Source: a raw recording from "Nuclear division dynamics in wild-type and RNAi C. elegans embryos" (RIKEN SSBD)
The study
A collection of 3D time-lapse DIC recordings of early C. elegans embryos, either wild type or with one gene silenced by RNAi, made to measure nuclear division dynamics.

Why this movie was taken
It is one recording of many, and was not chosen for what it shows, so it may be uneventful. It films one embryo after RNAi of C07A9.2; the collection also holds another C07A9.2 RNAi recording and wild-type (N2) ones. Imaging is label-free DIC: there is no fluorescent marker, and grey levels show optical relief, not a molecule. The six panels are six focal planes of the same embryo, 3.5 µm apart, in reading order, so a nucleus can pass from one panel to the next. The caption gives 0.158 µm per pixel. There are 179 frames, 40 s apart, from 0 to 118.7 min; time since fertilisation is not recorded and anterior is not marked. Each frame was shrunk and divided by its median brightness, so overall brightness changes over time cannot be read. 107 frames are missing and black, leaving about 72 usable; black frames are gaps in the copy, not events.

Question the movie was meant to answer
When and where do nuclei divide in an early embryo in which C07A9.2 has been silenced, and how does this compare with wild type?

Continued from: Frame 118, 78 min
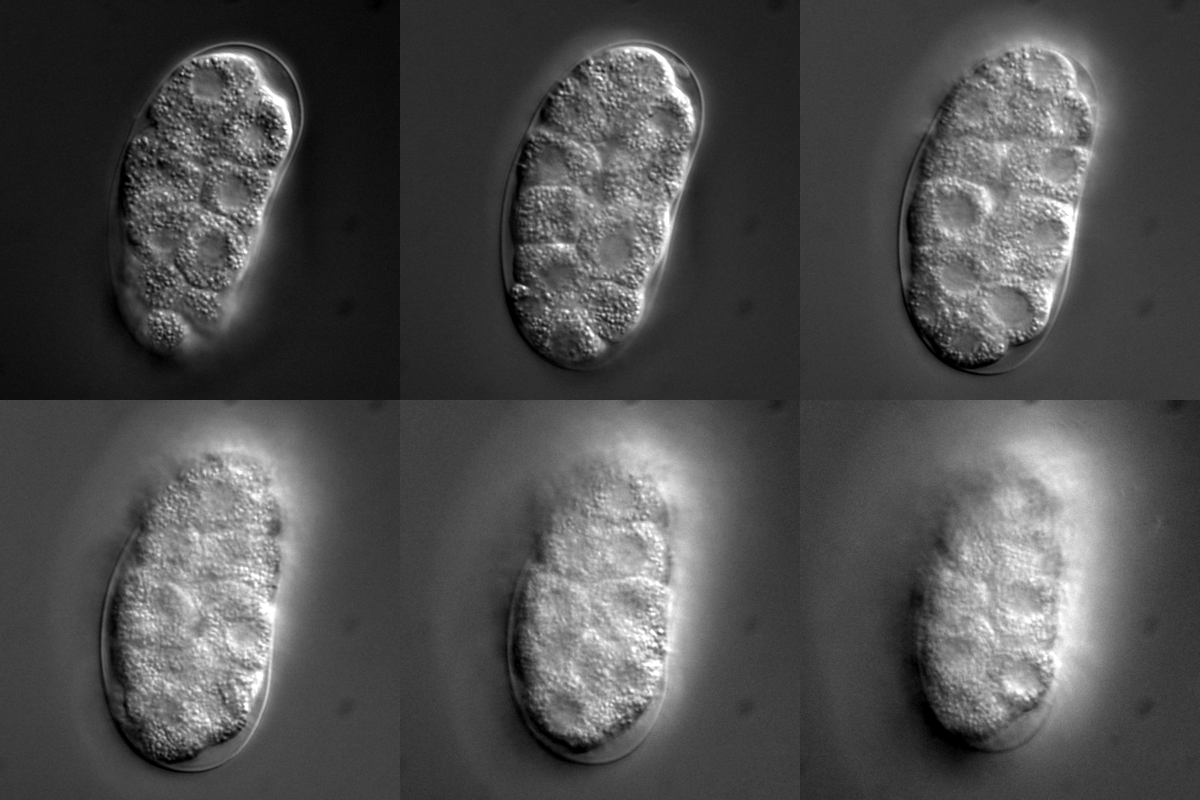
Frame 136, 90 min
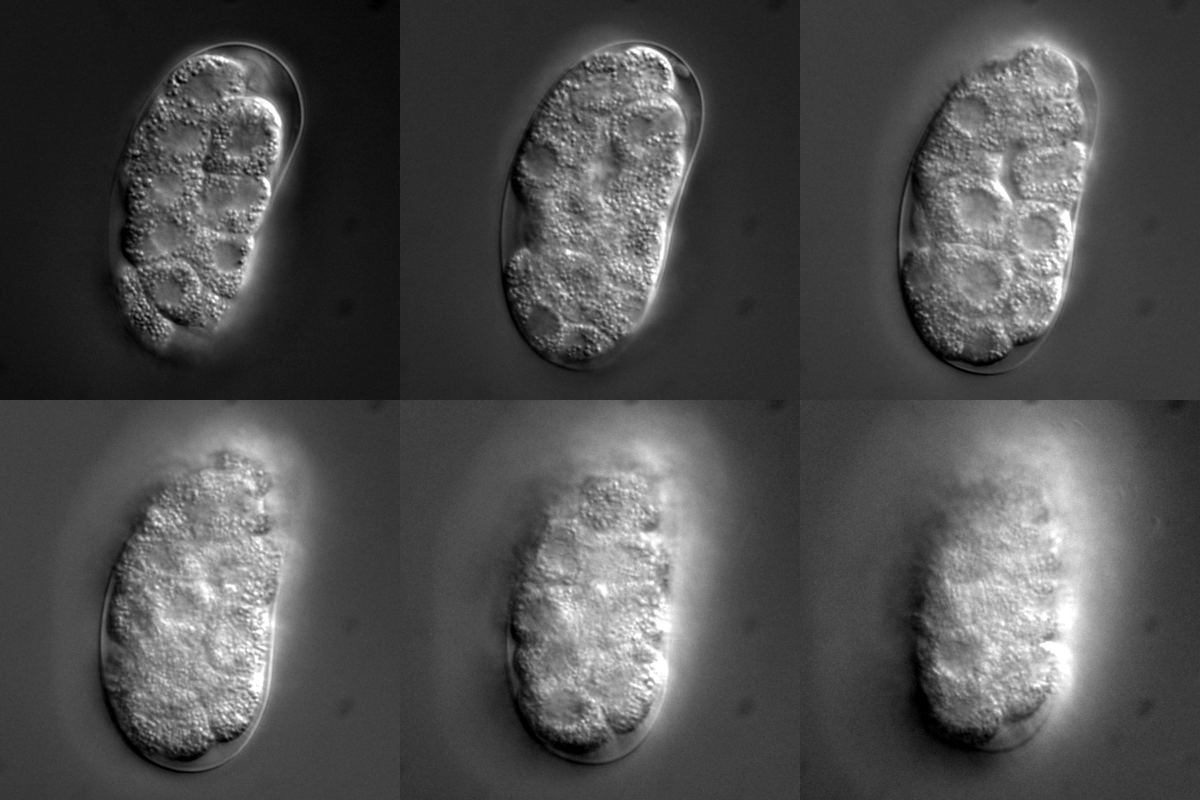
At least two AB descendants appear to be entering their next mitosis, while the two E daughters sink inward. The most anterior cell and one on the opposite flank from Ea and Ep still had round nuclei at 88 min. By 90 min each holds only a diffuse yolk-poor area, suggesting envelope breakdown, and the surface is notched again. Other flank nuclei remain intact, so entry is staggered. If no division was missed before 88 min, this cycle lasted about 25 minutes, supporting the slowing noted earlier.

Ea and Ep lie in tandem in the third plane with big, smooth nuclei. They occupy the places of the two flank cells born near 57 min, which makes the identity probable. Since 78 min both nuclei have shifted a further 3 µm or so toward the midline, and a cleft, perhaps blastocoel, borders the anterior one. In wild type, the long-cycling Ea and Ep ingress around now as apical actomyosin contracts. Embryo rolling could add to the shift, but neighbouring AB nuclei on the far flank have not moved with them.

Small cells at the posterior pole have nuclei, but I can no longer say which are D and P4.

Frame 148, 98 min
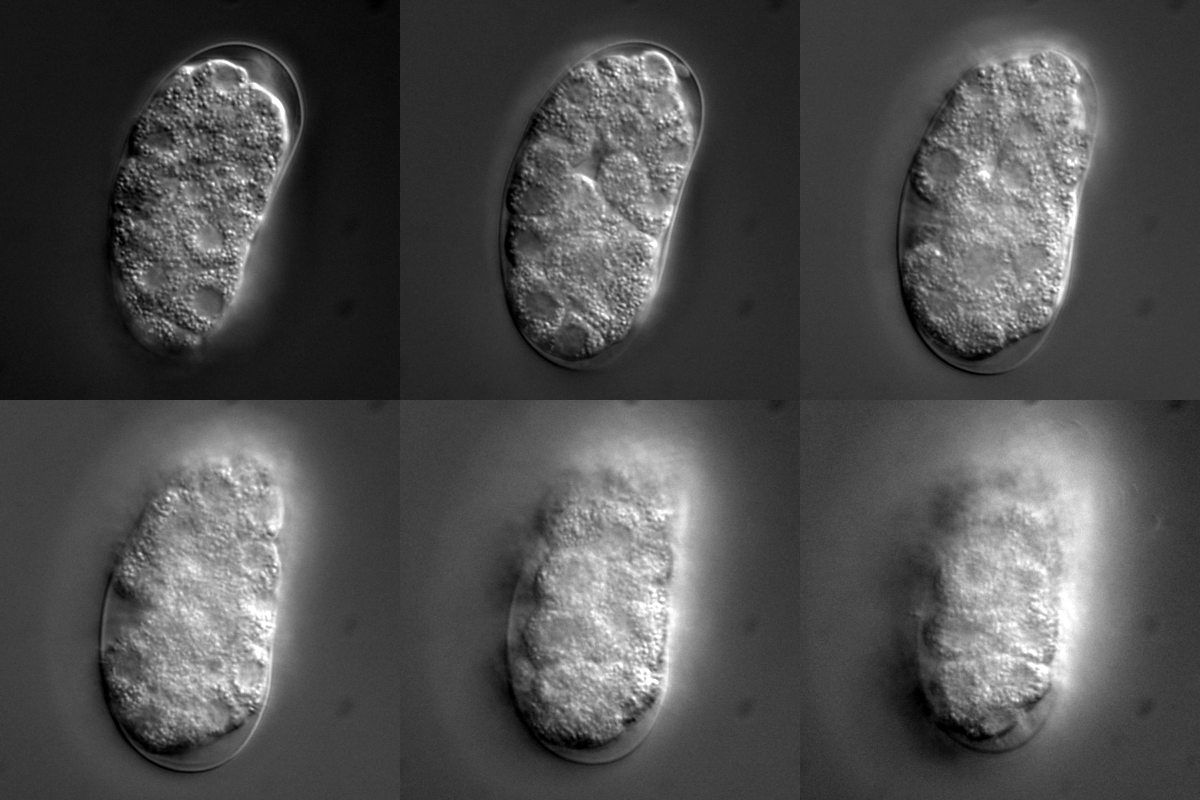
A further AB division has run through the embryo, and Ea and Ep are entering mitosis one after the other. By 91 to 93 min the anterior surface was scalloped into smaller, rounded cells, and by 98 min compact nuclei lie in the smoother upper layer. Most AB descendants have therefore probably divided, taking AB toward 32 cells, though I cannot count them all.

The two E daughters kept sharp, large nuclei through 95 min, by then about 7 and 5 µm further in than at 59 min. At 96 min Ea's nucleus had dissolved into a diffuse yolk-poor zone while Ep's was still sharp, and by 98 min Ep's had faded too, with Ea domed against the cleft. Envelope breakdown is therefore likely in both. Counted from E's division near 56 min, their cycle lasted roughly 40 minutes, close to the 42 minutes reported for wild type, against 24 for the MS daughters [PMC4152275]. That length strengthens the identification, and suggests the E-specific delay still works after C07A9.2 RNAi. In wild type, a late gap phase and high WEE-1.1 hold these cells in interphase while they ingress.

Two posterior cells keep intact nuclei side by side and could be D and P4.

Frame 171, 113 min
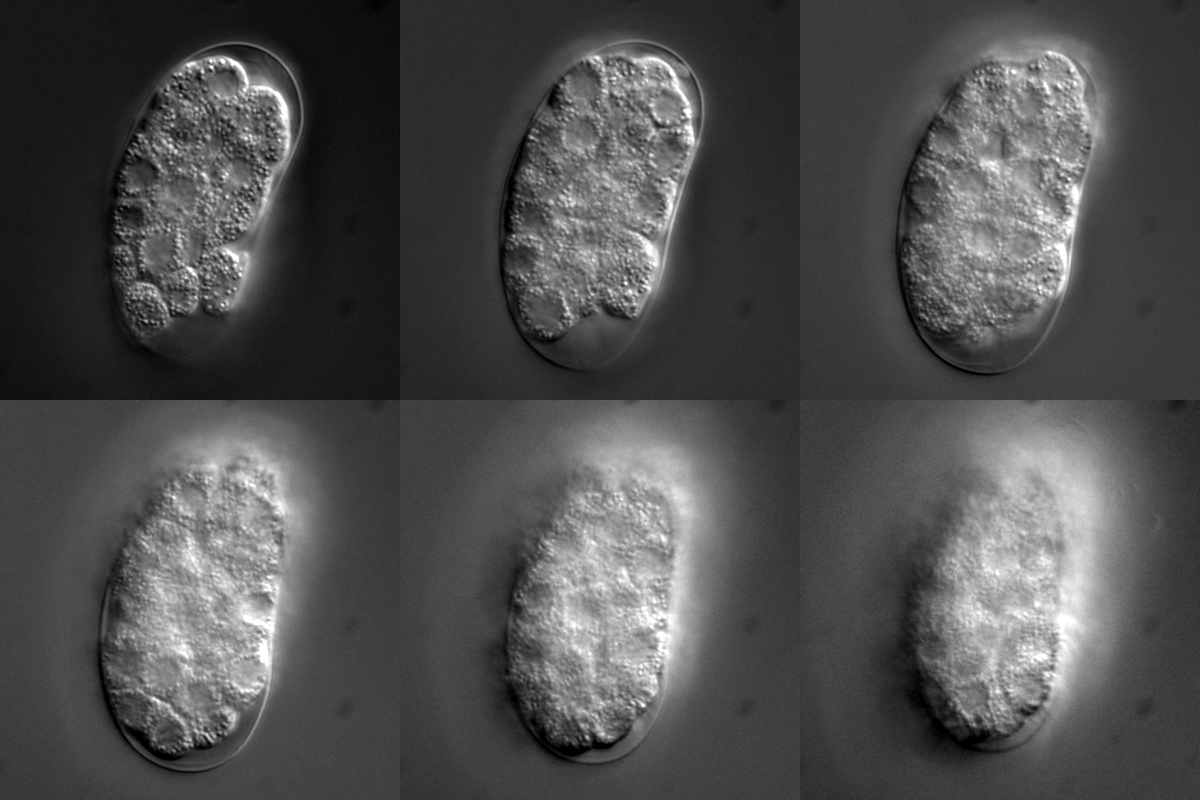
A posterior cell has just divided at the surface, and nuclei have returned where Ea and Ep lost theirs, while most visible AB descendants remain in a long interphase. At 108 to 109 min a single large nucleus filled one of the two uppermost posterior cells. By 112 min that cell had stretched sideways with no nucleus and a pale zone at each end, and by 113 min a deep cleft splits it into two small, rounded cells. It is probably a C descendant. Its neighbour at the pole keeps a large nucleus in the second plane. The whole posterior end had already withdrawn from the pole by 108 min, before this cleavage, so cell movements during gastrulation may contribute as well as mitotic rounding.

At 103 min at least three re-formed nuclei lie in the former territory of Ea and Ep, at different depths from the second to the fourth plane. They have therefore probably divided between 98 and 103 min, though the cleavage fell in a gap and neighbours could have moved in. The cleft beside them has narrowed but a remnant persists.

Many anterior and flank nuclei appear larger and smoother at 108 to 113 min than at 98 min, which suggests growth after the last AB round rather than arrest following C07A9.2 RNAi.

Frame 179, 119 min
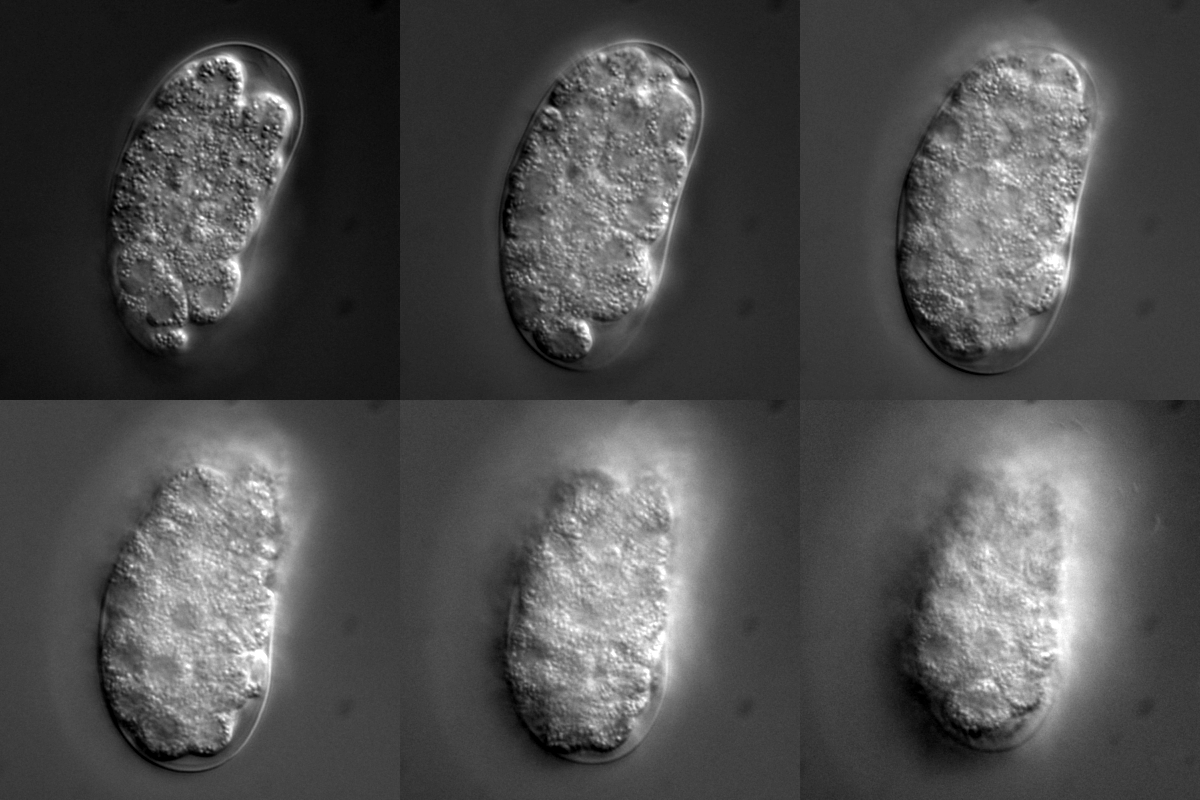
Many AB descendants now appear to be entering another mitosis together, as the recording ends. At 113 to 115 min their round, yolk-free nuclei were clear in the upper planes. By 118 to 119 min most had lost sharp outlines, leaving diffuse patches among the granules, which suggests envelope breakdown. New partitions are not clear, so I would not count daughters. The previous round began near 91 min, giving a cycle of roughly 27 minutes, close to the 25 or so in wild-type recordings and with no sign of arrest after C07A9.2 RNAi.

The posterior cells are finishing a round of their own. The two cells split by 113 min have rebuilt nuclei, one visible by 114 to 115 min and both distinct by 118 min. The cell at the pole then followed: its large nucleus faded by 114 to 115 min, it was pinched into a dumbbell at 115 min, and by 118 min its posterior half is a separate small cell with its own nucleus. So mitosis explains at least part of the rounding and clefts there. These cells are probably C or D descendants, which in wild type also divide out of step with AB.

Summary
The embryo divides quickly without growing. Centrosomes and cortical polarity place each spindle, and lineage-specific clocks set when each cell divides. The pronuclei met by 1 min and centred by 3 min, and the zygote had divided unequally into AB and P1 by 9 min. AB cleaved at 22 min and P1 by 24 min, into EMS and a smaller P2. ABa and ABp divided nearly together around 34 min, EMS around 39 min and P2, unequally, by about 42 min.

Further AB rounds began near 49, 59–66 and 90 min, with another starting at 118–119 min. Nuclei re-formed as smooth, yolk-free discs after each round. MS and E divided around 54–57 min, C from 59 min, and P3 unequally between 68 and 71 min. Ea and Ep moved inward 5 to 7 µm between 59 and 95 min, entered mitosis at 96–98 min and had probably divided by 103 min. Two posterior cells, probably C or D descendants, divided at 112–115 min. Cells repeatedly rounded, flattened together and rolled inside the eggshell.

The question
The movie answers partly. Timing and position are clear through the eight-cell stage, and the order MS, E, C, P3 can be followed after it. From the 16-cell AB stage rounds remain recognisable, but exact counts and most sister pairs do not. Gaps hide most envelope breakdowns and anaphase onsets.

Nothing seen is clearly abnormal. In a wild-type (N2) recording P2 cleaves about three minutes after EMS and the EMS daughters divide about 17 minutes after birth, much as here. In two N2 recordings the later AB rounds are about 16, 25 and 25 minutes apart. Here the same three cycles span about 70 minutes rather than 67. This is one embryo with many gaps and knockdown was not verified, so a modest timing defect or ineffective RNAi cannot be excluded.

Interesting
1. AB cycles lengthened from about 12–16 minutes to about 25–28 after the 59–66 min round. N2 embryos slow in the same way, and the published wild-type average for the 16-cell AB cycle is 28 minutes [PMC4152275], so this is probably normal slowing rather than an effect of splicing loss. I am fairly confident of the slowing. Tracking labelled histone and PCNA in several RNAi and N2 embryos at the same temperature would show any small difference.

2. Ea and Ep went about 40 minutes between divisions while moving inward, close to the wild-type 42 minutes. That delay needs signalling from P2 and embryonic transcription of *wee-1.1* [PMC4152275], so both probably still work here. The cycle length is fairly secure; the identity rests on following two cells across gaps. An *end-1* reporter and measured C07A9.2 knockdown would test it.

3. Nuclei in different cells moved oppositely in depth at 29–31, 37–45 and 55–57 min, mostly around divisions. Mitotic elongation under confinement could drive this rolling. The opposing motion is clear; the cause is a guess. Membrane-labelled embryos could be compared with and without the eggshell or compression.

